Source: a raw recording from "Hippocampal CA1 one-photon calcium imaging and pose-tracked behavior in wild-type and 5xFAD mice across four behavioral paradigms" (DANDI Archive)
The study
The authors image dorsal CA1 of freely moving mice through a GRIN lens with a head-mounted miniscope, in open fields and a contextual fear task. In the plain open field and the fear task, wild-type and 5xFAD (Alzheimer's amyloid model) mice received saline or the NMDA-receptor antagonist MK-801.

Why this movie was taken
It is one of 201 sessions collected to ask how CA1 cells represent place, movement, objects and context across days, genotypes and treatments. Mouse F14, a 12-month-old 5xFAD male, explores a round 98 cm arena on day 3 of 3, one day after saline; no injection today. GCaMP6s brightens as calcium rises. Left: fluorescence, fixed contrast. Right: local dF/F above each pixel's 30th percentile, diffuse background removed, black 0 to white +78.5%. The 59.43 s clip starts 177 s into the session; each of 178 frames averages 10 (about 0.34 s), hiding faster changes. Pixels 2.53 µm; motion-corrected by the authors, lossy compression; the view may be rotated or mirrored. Behaviour, not shown: by the wall 0-36.0 and 49.2-50.7 s, otherwise middle zone; rearing scored in several bouts before 13.6 s and at 58.9 s; mostly slow until about 36 s, faster after.

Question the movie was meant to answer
Which places in the field change in calcium signal, when, and does this relate to the mouse's speed, rearing or position?

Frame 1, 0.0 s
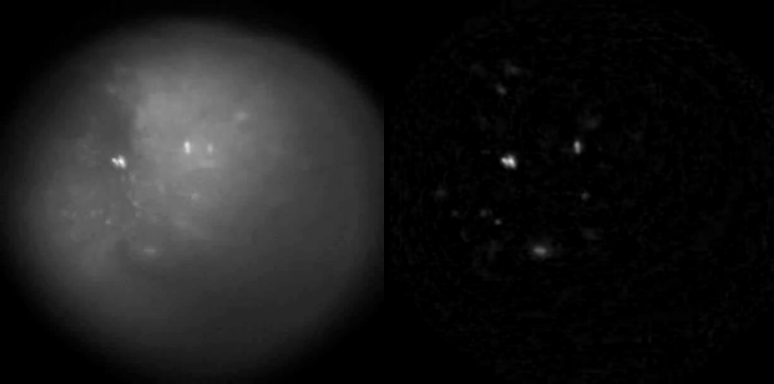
Dorsal CA1 is a thin sheet of pyramidal neurons, here seen through a GRIN lens in a 12-month-old 5xFAD mouse. When a pyramidal cell fires, especially in bursts, voltage-gated channels and NMDA receptors let calcium in; GCaMP6s binds it and brightens, then fades over a second or more, so each flash is a slow, smoothed report of spiking. From other work, CA1 coding is sparse: many cells are place cells that fire in one part of an arena, with rates also shaped by speed, and amyloid models can show both silent and hyperactive cells. This clip asks which cells become active as the mouse goes from slow, wall-side exploration with rearing to faster movement in the middle zone.

At the start the network is in a sparse state. One compact, two-lobed source, perhaps two touching cells, is strongly above its own baseline beside the edge of a dim patch, and a small elongated source is active within the brighter tissue. A third, more blurred source, probably deeper, is moderately raised, and several small ones are weakly so. Most of the field sits near baseline, although silent or unlabelled cells would look the same. The mouse is by the wall, but one frame cannot tie these cells to place or rearing.

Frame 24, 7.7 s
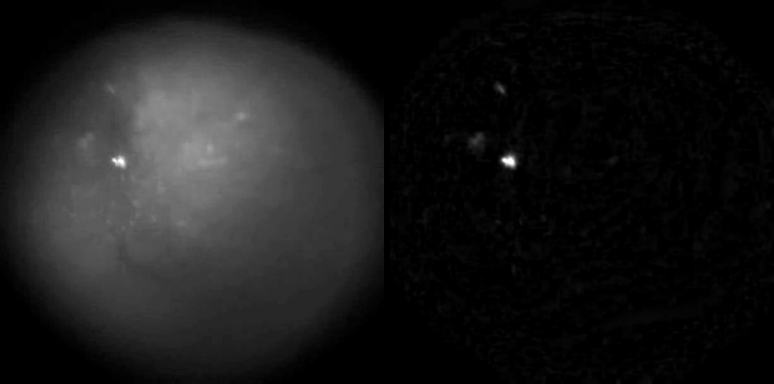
The cells active at the start fall quiet, and after several seconds of weak, scattered activity a partly different group fires, with the two-lobed source joining last. The two-lobed source is back at baseline by 1.3 s, as expected if its burst had ended and calcium was being pumped out and buffered. It has a second event about half as large at 2.4 s and is silent again by 3.4 s. The elongated and blurred sources fade by about 2.5 s, and a small cell just below the two-lobed source has a brief, weak event of its own from 3.7 s.

At 6.7 s an elongated cell at the dim patch's upper edge and a diffuse, probably deeper, pair across the patch flare within one step. The two-lobed source follows at 7.1 s, more strongly than at the start, and stays high through 7.7 s while the other two already dim. This opposite course points to new spiking in separate cells rather than one focus shift.

Rearing does not explain it alone: the bouts at 0.6-3.0 and 3.8-5.0 s pass in a nearly silent field, whereas this group fires inside the bout at 5.9-8.0 s. The mouse stays by the wall and almost still, so exact position or internal state remain possible.

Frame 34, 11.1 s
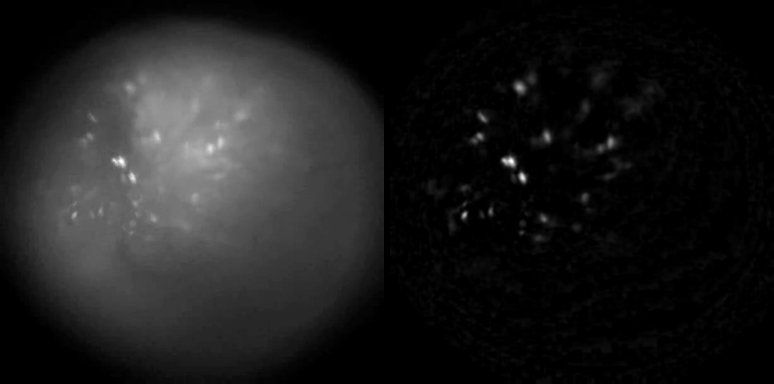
CA1 leaves its sparse state and recruits many more cells over about three seconds, still at the wall. The two-lobed source stays strong throughout, dipping only slightly at 11.1 s, so it probably fires repeatedly. Its immediate neighbour, the small cell that was weakly active at 3.7 s, joins at 8.4 s, is very strong from 9.4 to 10.7 s, then falls as calcium clears faster than new spikes add it.

Elsewhere the cast changes: diffuse, probably deeper sources rise around 8.4-9.4 s and fade, small cells in and below the dim patch strengthen by 10.1 s, and new cells appear at the patch's upper edge and in the brighter tissue by 11.1 s. These staggered rises argue against a single focus shift and for overlapping bursts, perhaps driven by shared input, changing position or arousal.

The build-up begins about 1.5 s before the rearing bout at 9.8-10.4 s and goes on after it ends, so that bout did not start it. Speed is only about 3 cm/s, a little above the near-stillness before. Amyloid-related hyperactivity cannot be judged from one mouse.

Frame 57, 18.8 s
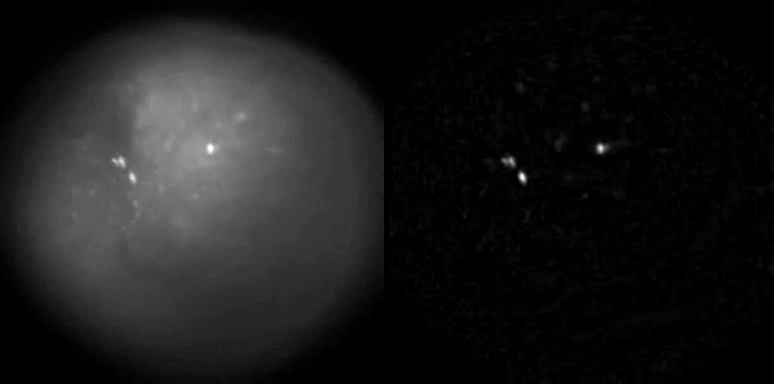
CA1 holds its broad recruitment until about 14 s, thins out, then rallies briefly around 16.5 s before most cells fall quiet. The two-lobed source fires strongly from 11.4 to 14.4 s, is almost silent by 15.8-16.1 s, flares again at 16.5 s and stays high to 18.1 s. Its neighbour fades to a low at 13.4-13.8 s, fires anew at 14.4 s and is very strong at 16.1 s, when the two-lobed source is off; both are high at 17.5 s. This opposite timing in adjacent cells shows separate firing, not a shared focus shift or light spilling between them.

Other cells have brief turns: an elongated one in the dimmer tissue below the patch bursts at 12.8-13.8 s, perhaps a soma with a proximal dendrite, and a small one nearby at 14.8 s. One in the brighter tissue rises at 16.1 s and is very strong from 16.5 s, with a streak beside it that fades within a second. By 18.8 s mainly this cell, the neighbour and the two-lobed source remain.

The first decline follows the end of the rearing bout at 11.9-13.6 s, but the rally at 16.5 s comes without rearing, so rearing is not required. The mouse stays by the wall at 1-2 cm/s, so exact position or internal state could contribute.

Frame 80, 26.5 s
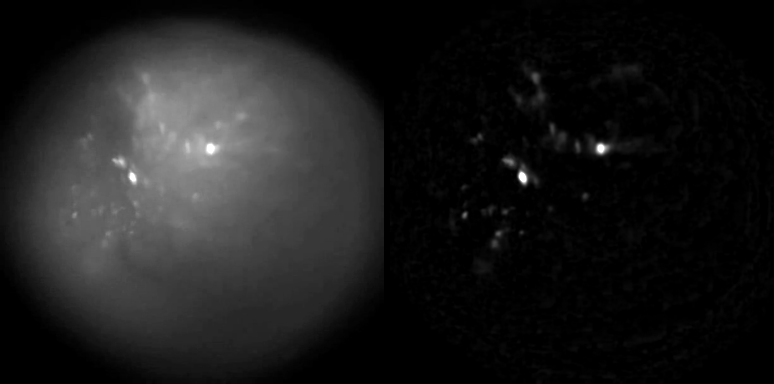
CA1 falls nearly quiet, then recruits a second broad group of cells, this time outside any scored rearing. By 20.1 s the two-lobed source is near baseline and its neighbour is weak, as calcium clears faster than new spikes add it. The brighter-tissue cell stays moderately raised, with a weaker partner beside it.

From 22.8 s the neighbour fires without the two-lobed source and stays very strong through 26.5 s, which probably means repeated bursts. A small cell lower in the brighter tissue peaks at 23.5-23.8 s. By 25.2 s many small sources in and below the dim patch are up. At 26.2 s the brighter-tissue cell flares and the two-lobed source has a single short burst, already fading at 26.5 s as diffuse sources rise along the patch's upper edge, perhaps deeper cells or dendrites.

The staggered order again suggests overlapping bursts, though slight focus change could add to the diffuse rises. The mouse averages only 1-2 cm/s at the wall here, so neither rearing nor running is needed for recruitment; exact position, brief speed changes or shared input remain possible.

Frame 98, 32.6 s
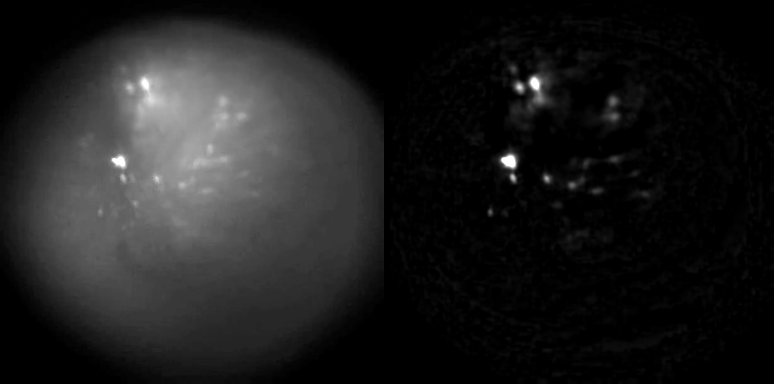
CA1 swaps one active group for another while the mouse is still at the wall, not rearing and mostly slow. At 27.5-28.5 s the neighbour keeps a strong signal with a weaker companion, while the two-lobed source is off and the brighter-tissue cell fades, as expected if calcium is cleared after its burst.

At 29.2-29.5 s the two-lobed source flares strongly with a small group below the dim patch, as the mouse speeds up slightly to about 7 cm/s. By 30.6 s many blurred, elongated sources rise across the brighter tissue, perhaps deeper somata or dendrites, or cells stretched by lens aberration. The two-lobed source then fades with a half-time of about 0.8 s, close to its other decays, so by 31.6 s its burst has simply ended.

It flares again at 31.9 s. The neighbour is nearly silent; a different small cell beside it fires instead, peaking at 32.2 s. A pair with a diffuse glow then lights at the patch's upper edge, one member from 32.2 s and the other by 32.6 s. This turnover, before the faster movement begins, shows that sustained running is not required; changing position along the wall remains possible.

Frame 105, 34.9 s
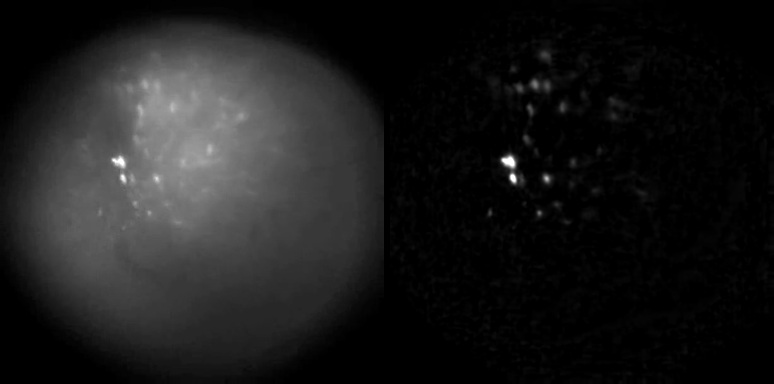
CA1 goes through a third broad recruitment, which spreads along the edge of the dim patch and then decays. The pair at the upper edge gains a third cell at 32.9 s as a bead-like row below it lights up. Signal extends further down the row by 33.6 s, when a small cell beyond its lower end flares, and the brighter tissue also glows more, probably from summed neuropil and out-of-focus activity.

The beads could be separate somata or parts of one process, since a thin strand seems to join some of them. Nearby CA1 cells generally do not share place fields, so this order need not map the mouse's path. The early blur turning crisp hints at a focus change, but one cannot explain everything: the two-lobed source, weaker at 33.2-33.6 s, is strong again by 34.2 s with the small cell beside it, while the row fades.

By 34.9 s mainly these two remain strong, with a weaker cell nearby. The mouse is still by the wall and not rearing, before its faster movement.

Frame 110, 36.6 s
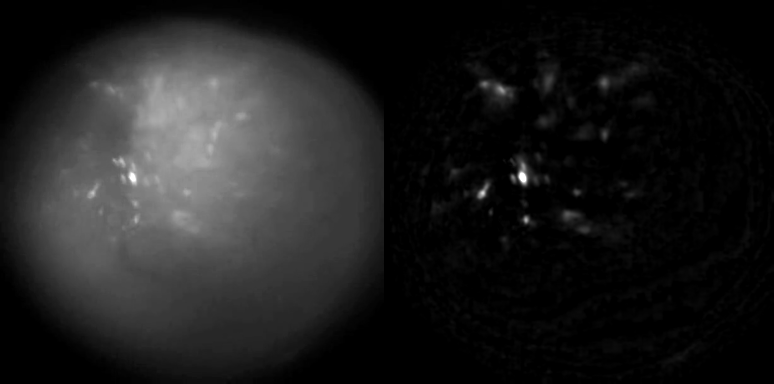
CA1 lets one set of cells fall silent, then recruits a mostly different set as the mouse leaves the wall at 36.0 s and starts moving faster, at about 15 cm/s. The two-lobed source dims steadily from 35.3 to 36.3 s, followed more slowly by the small cell beside it. This gradual fade fits calcium clearance after their bursts. The bead-like row also disappears, leaving little activity by 35.9 s.

At 36.3 s the elongated cell below the dim patch rises, with diffuse sources at the patch's upper edge and in the brighter tissue. By 36.6 s these strengthen and the neighbour flares from near silence within one step.

The timing fits input linked to speed or to the new location. However, the elongated cell and the neighbour had both burst earlier at the wall, at 12.8 and 22.8 s, with the mouse slow, so neither cell is tied to the middle zone or to running. Faster movement could also shift focus, exaggerating the blurred, near-simultaneous rises; the compact flare more likely reflects real firing.

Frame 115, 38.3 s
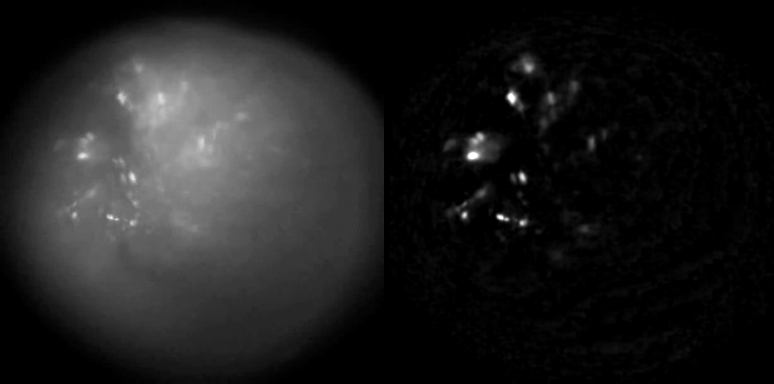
CA1 hands activity from the set recruited as the mouse left the wall to a new set, now in the middle zone during the faster period. The neighbour fades gradually from its peak, and the elongated cell dims through 37.9 s, as expected when calcium is cleared after bursts. The diffuse sources at the dim patch's upper edge are nearly gone by 37.3 s.

New cells rise faster than these fade. At 37.6 s a compact cell flares between the dim patch and the brighter tissue, and a touching pair flares below the neighbour. At 37.9 s two cells with a diffuse glow rise across the patch, and a very strong one joins beside them at 38.3 s. In the same step a small cell below the patch flares and a strand brightens past it, running through the site of the elongated cell. That cell is still dimming, so the strand is probably a process of another cell, or neuropil.

Because the neighbour stays compact throughout, a focus shift is unlikely to explain all these staggered rises. Changing position could drive the turnover, as in place cells, but speed changes too, so one crossing cannot separate them.

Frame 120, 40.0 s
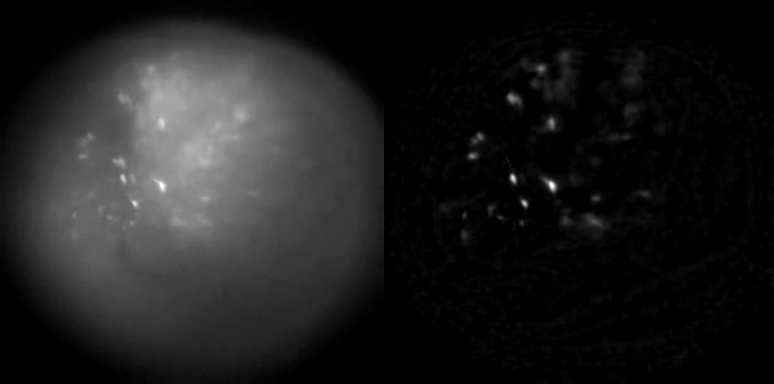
CA1 passes activity from the cells near the dim patch to a partly new set along and inside the brighter tissue, while the mouse moves through the middle zone in the faster period. The very strong cell across the patch, the touching pair and the compact cell by the brighter tissue fade over one to two seconds, as expected if their bursts have ended. The glow around the very strong cell and the strand near the elongated cell's site fade sooner, so they probably come from other, deeper cells or neuropil.

At the neighbour's site, one cell falls as the cell touching it peaks around 38.6-39.3 s, again showing separate firing. A small cell below them strengthens from 39.3 s. An elongated cell at the brighter tissue's edge appears at 39.6 s and flares at 40.0 s, when a diffuse source inside is also raised.

The opposite changes argue against one focus shift, although the blurred rises could include some. Rapid turnover fits place coding during movement, but speed remains confounded.

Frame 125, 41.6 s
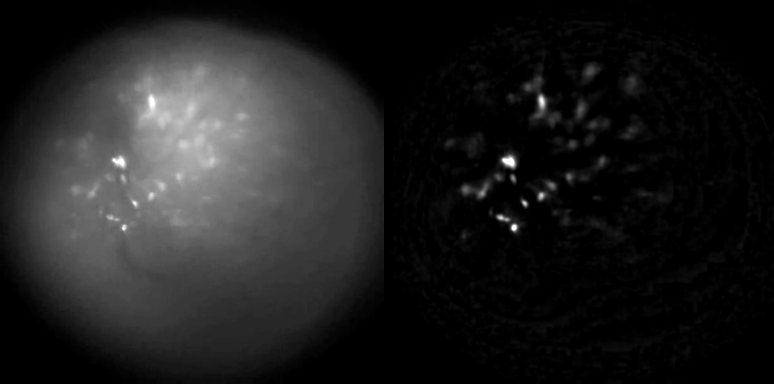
CA1 builds from a handful of sequentially active cells into another broad recruitment, this time with the mouse in the middle zone at about 11 cm/s. A small round cell below the dim patch flares within one frame at 40.3 s, stays very strong to 41.0 s, then weakens. The elongated cell at the brighter tissue's edge fades as its burst ends. The two-lobed source starts weakly at 40.3 s and is very strong by 41.0 s, while its neighbour stays silent; an elongated cell on the patch's border with the brighter tissue also flares at 41.0 s. The two-lobed source therefore fires away from the wall as well as beside it.

By 41.6 s many blurred sources rise across the brighter tissue and another cluster appears below the patch, including the touching pair. Small cells between these groups stay sharp while fading, so a focus shift alone is unlikely, though it could add to this late spread. Shared input is plausible: ripple-related synchrony would need a pause, and place or speed drive remains possible.

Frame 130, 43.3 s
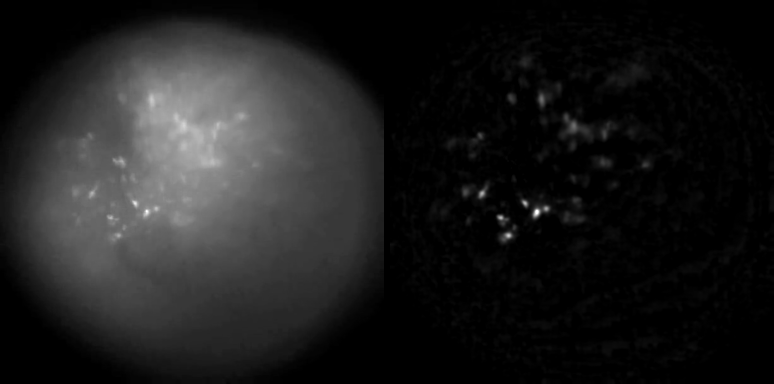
CA1 winds down its broad recruitment while a few cells below the dim patch take turns firing, with the mouse still in the middle zone at about 13 cm/s. The two-lobed source and the elongated cell on the patch's border with the brighter tissue fade from 41.6 s, as expected when bursts end and calcium is cleared.

Below the patch, the touching pair peaks at 42.0 s as the round cell beside it fades. The elongated cell with a tapering process, probably a soma with its proximal dendrite, peaks at 42.3 s; it is the cell that burst at 12.8 s by the wall and at 36.6 s on leaving it. A cell below the pair appears then and peaks around 42.6-43.0 s; another, nearer the brighter tissue, rises at 43.0 s and is strong by 43.3 s.

Many separate blurred sources in the brighter tissue give way to a weaker, merged glow, perhaps neuropil, deeper cells or a slight focus change. The staggered peaks argue against one synchronous event for these sharper cells; changing position or speed could drive them.

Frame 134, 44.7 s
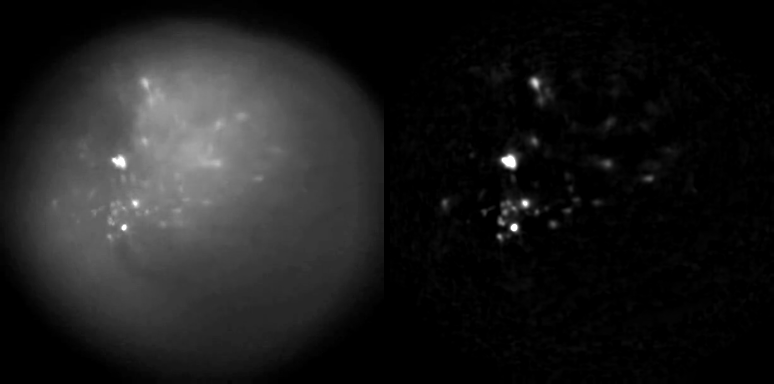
CA1 hands activity to a few strongly firing cells as the mouse, still in the middle zone, slows from about 13 to 3 cm/s after 44 s. The two-lobed source goes from silent to very strong between 43.6 and 44.0 s and stays so to 44.7 s, which suggests continued bursting. The round cell below the patch that fired at 40.3 s starts again at 43.6 s, as a cell touching it peaks, and is very strong from 44.0 s.

Nearby, the cell closest to the brighter tissue fades while its neighbour stays strong, and the cell with the tapering process falls nearly silent. A cell at the patch's upper edge turns on at 44.0 s beside a blurred source; it lies where the stronger of the upper-edge pair fired at the wall at 32.6 s.

Many weak sources below the patch sharpen as the brighter tissue's glow fades, so a slight focus change may contribute. It would not readily explain the sustained, very strong flares. These cells begin as running ends and stay active while the mouse is slow, so fast running does not sustain them; position, the act of slowing or shared input are plausible.

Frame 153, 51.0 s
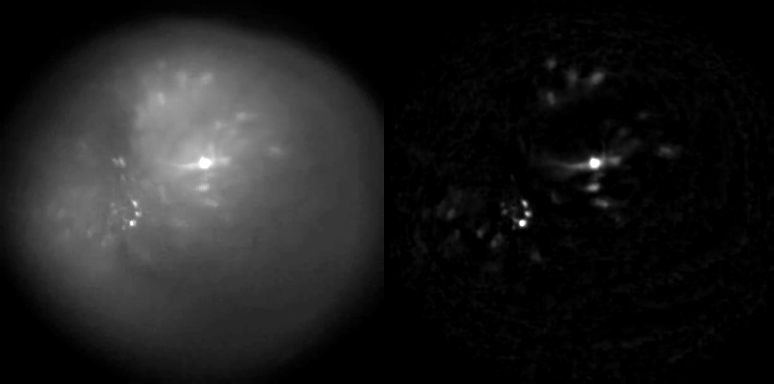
CA1 rebuilds an edge ensemble in steps, then switches to different cells around a brief wall visit. The two-lobed source weakens by 46.7 s. At 47.0-47.3 s, with the mouse slow, an elongated source on the dim patch's border flares first, with a short beaded strand below it; it lies at the top of the bead-like row lit at the wall near 33 s. The two-lobed source is very strong again from 47.7 s, probably a new burst, and the upper-edge cell recovers with it while the border source already fades. This lag of about half a second argues against one focus shift and for overlapping bursts, perhaps with shared input.

At 48-49 s the mouse speeds up, and by 50.0 s, at the wall (49.2-50.7 s), these sources have dropped. Below the patch, the round cell fades from its sustained signal while a neighbour flares at 49.7 s; another cell beside them flares at 50.7 s, so adjacent cells again take turns.

At 51.0 s, just after the mouse leaves the wall, a very strong source flares in the brighter tissue with tapering extensions, perhaps a soma and dendrites stretched by lens aberration. The still-sharp small cells argue against focus alone. The switch fits position-related input, but one visit cannot separate that from speed or chance.

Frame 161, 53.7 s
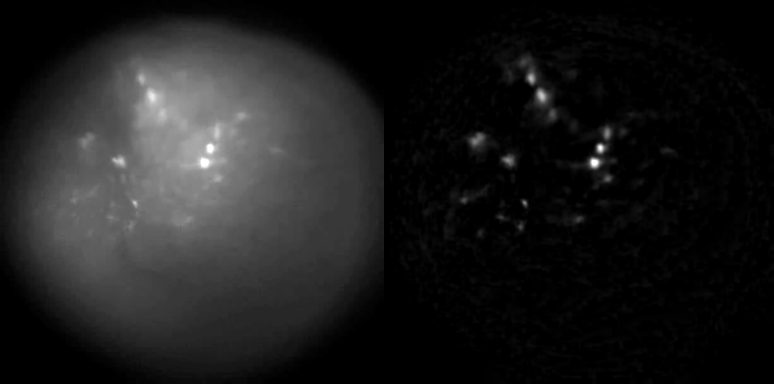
CA1 extends the burst that began after the wall visit, then adds a second group while the mouse stays in the middle zone at about 6-8 cm/s. The very strong cell in the brighter tissue is joined at 51.4 s by an adjacent one, the brighter-tissue cell that fired at 16.5 and 26.2 s while the mouse was slow at the wall. This cell is therefore not tied to the middle zone or to running. Both stay strong through 53.7 s while slowly shrinking, as expected if firing eases and calcium clears slowly from their somata.

Their tapering streaks peak at 51.4 s and mostly fade by 52.4 s. Thin dendrites can clear calcium faster than somata, but brief neuropil activity or out-of-focus light could look the same, since the clipped display hides any early drop in the somata. Below the dim patch, the dominant small cell fades by 52.4 s.

At 53.4 s a slanting row of two or three beads lights up inside the patch's upper border, and by 53.7 s a diffuse source in the patch and the two-lobed source join. It resembles the row near 33 s but lies on other sites: the earlier beads stay dark, and its strongest bead is where an elongated border cell fired at 41.0 s. It is therefore a different set of cells or processes; a slight focus shift could add to these blurred rises.

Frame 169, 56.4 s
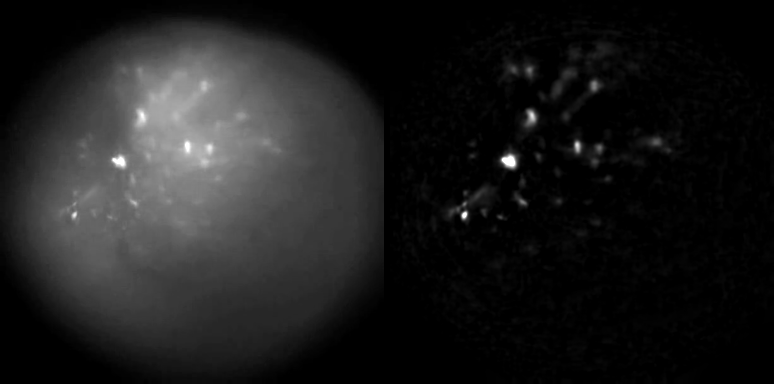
CA1 passes activity through two brief ensembles while the mouse stays in the middle zone at about 11-16 cm/s, before the rearing scored at 58.9 s. The slanting row and the two-lobed source peak at 54.1 s, as the touching pair below the patch flares. By 54.4 s several other small cells there are active, one very strong, with a faint streak running past it. The earlier pair in the brighter tissue fades gradually, as expected from calcium clearance.

The two-lobed source is almost silent by 55.1-55.4 s. Its half-time, about 0.7 s, matches its decays after earlier bursts, so ordinary calcium clearance explains the drop without a focus change. It recovers at 56.1 s and is very strong at 56.4 s, a new burst. The streak returns at 56.1 s with a second flare of the small cell below it, which had also fired with it at 54.4 and 38.3 s, while the very strong cell keeps fading. The streak could thus be a process of that small cell, or of an unseen cell firing with it.

A cell on the patch's border and one beside the fading pair then join, the latter the small elongated source active at 0.0 s at the wall, with blurred, probably deeper, strands. Repeated bursting within one zone points to finer position, speed or shared input rather than zone alone.

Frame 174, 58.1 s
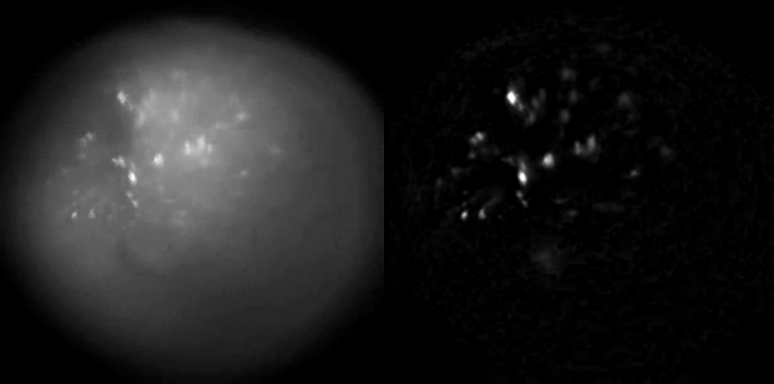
CA1 hands activity from one ensemble to another within two seconds, with the mouse still in the middle zone at about 16 cm/s and about a second before the rearing scored at 58.9 s. The two-lobed source fades steadily from 56.4 s to near silence by 58.1 s, as expected when a burst ends and calcium is cleared. The streak below the patch and the strands in the brighter tissue fade sooner.

Their replacements rise faster than the earlier cells decay. By 57.1 s a pair with a diffuse glow in the patch, a compact cell just inside the brighter tissue and a cell with a thin tail, perhaps a dendrite, are active. By 57.4 s the compact cell at the patch's upper edge is very strong and stays bright, probably from continued firing. At 58.1 s the neighbour flares from silence just below the fading two-lobed source, and a small cell with a curved process appears below the patch.

The upper-edge cell, the pair in the patch and the neighbour also fired together at 36.6-38.3 s, when the mouse was about as fast, though in another order. A partly repeated ensemble would fit shared drive from speed or from a similar place; two occurrences cannot tell. The turnover begins before the scored rearing, so preparation to rear also remains possible.

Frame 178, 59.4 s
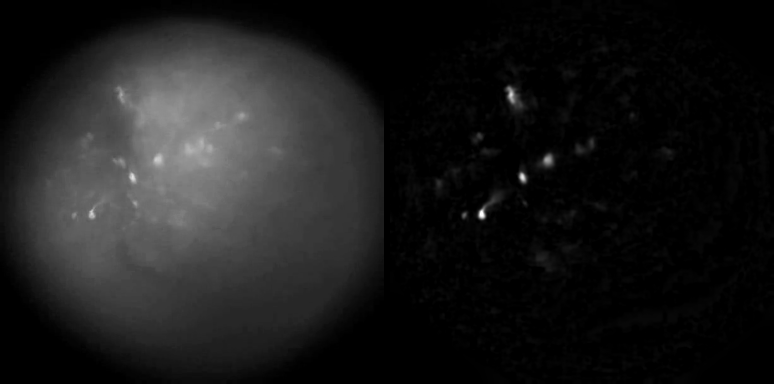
CA1 narrows to a few cells as rearing is scored from 58.9 s, with no broad new recruitment. Below the dim patch, the small cell with the curved process flares by 58.4 s and stays strong to the end. Its process brightens with it and widens away from the soma, probably a proximal dendrite invaded by back-propagating spikes, although overlapping neuropil could look similar.

Other cells wind down: its small neighbour fades, the diffuse sources in the brighter tissue are nearly gone by 58.8 s, and the neighbour of the two-lobed source stays very strong until 59.1 s before dimming. The upper-edge cell dims as an irregular patch with a diffuse glow shows beside it, perhaps its dendrites or other cells, or a slight focus change. The compact cell just inside the brighter tissue dips, then recovers by 59.4 s, probably firing again.

The main rise precedes the scored rearing by about half a second, so rearing itself did not start it, though preparation could have. Across the clip, ensembles change at the wall and away from it, in slow and faster periods; linking them to place or speed needs position tracking and repeated visits.

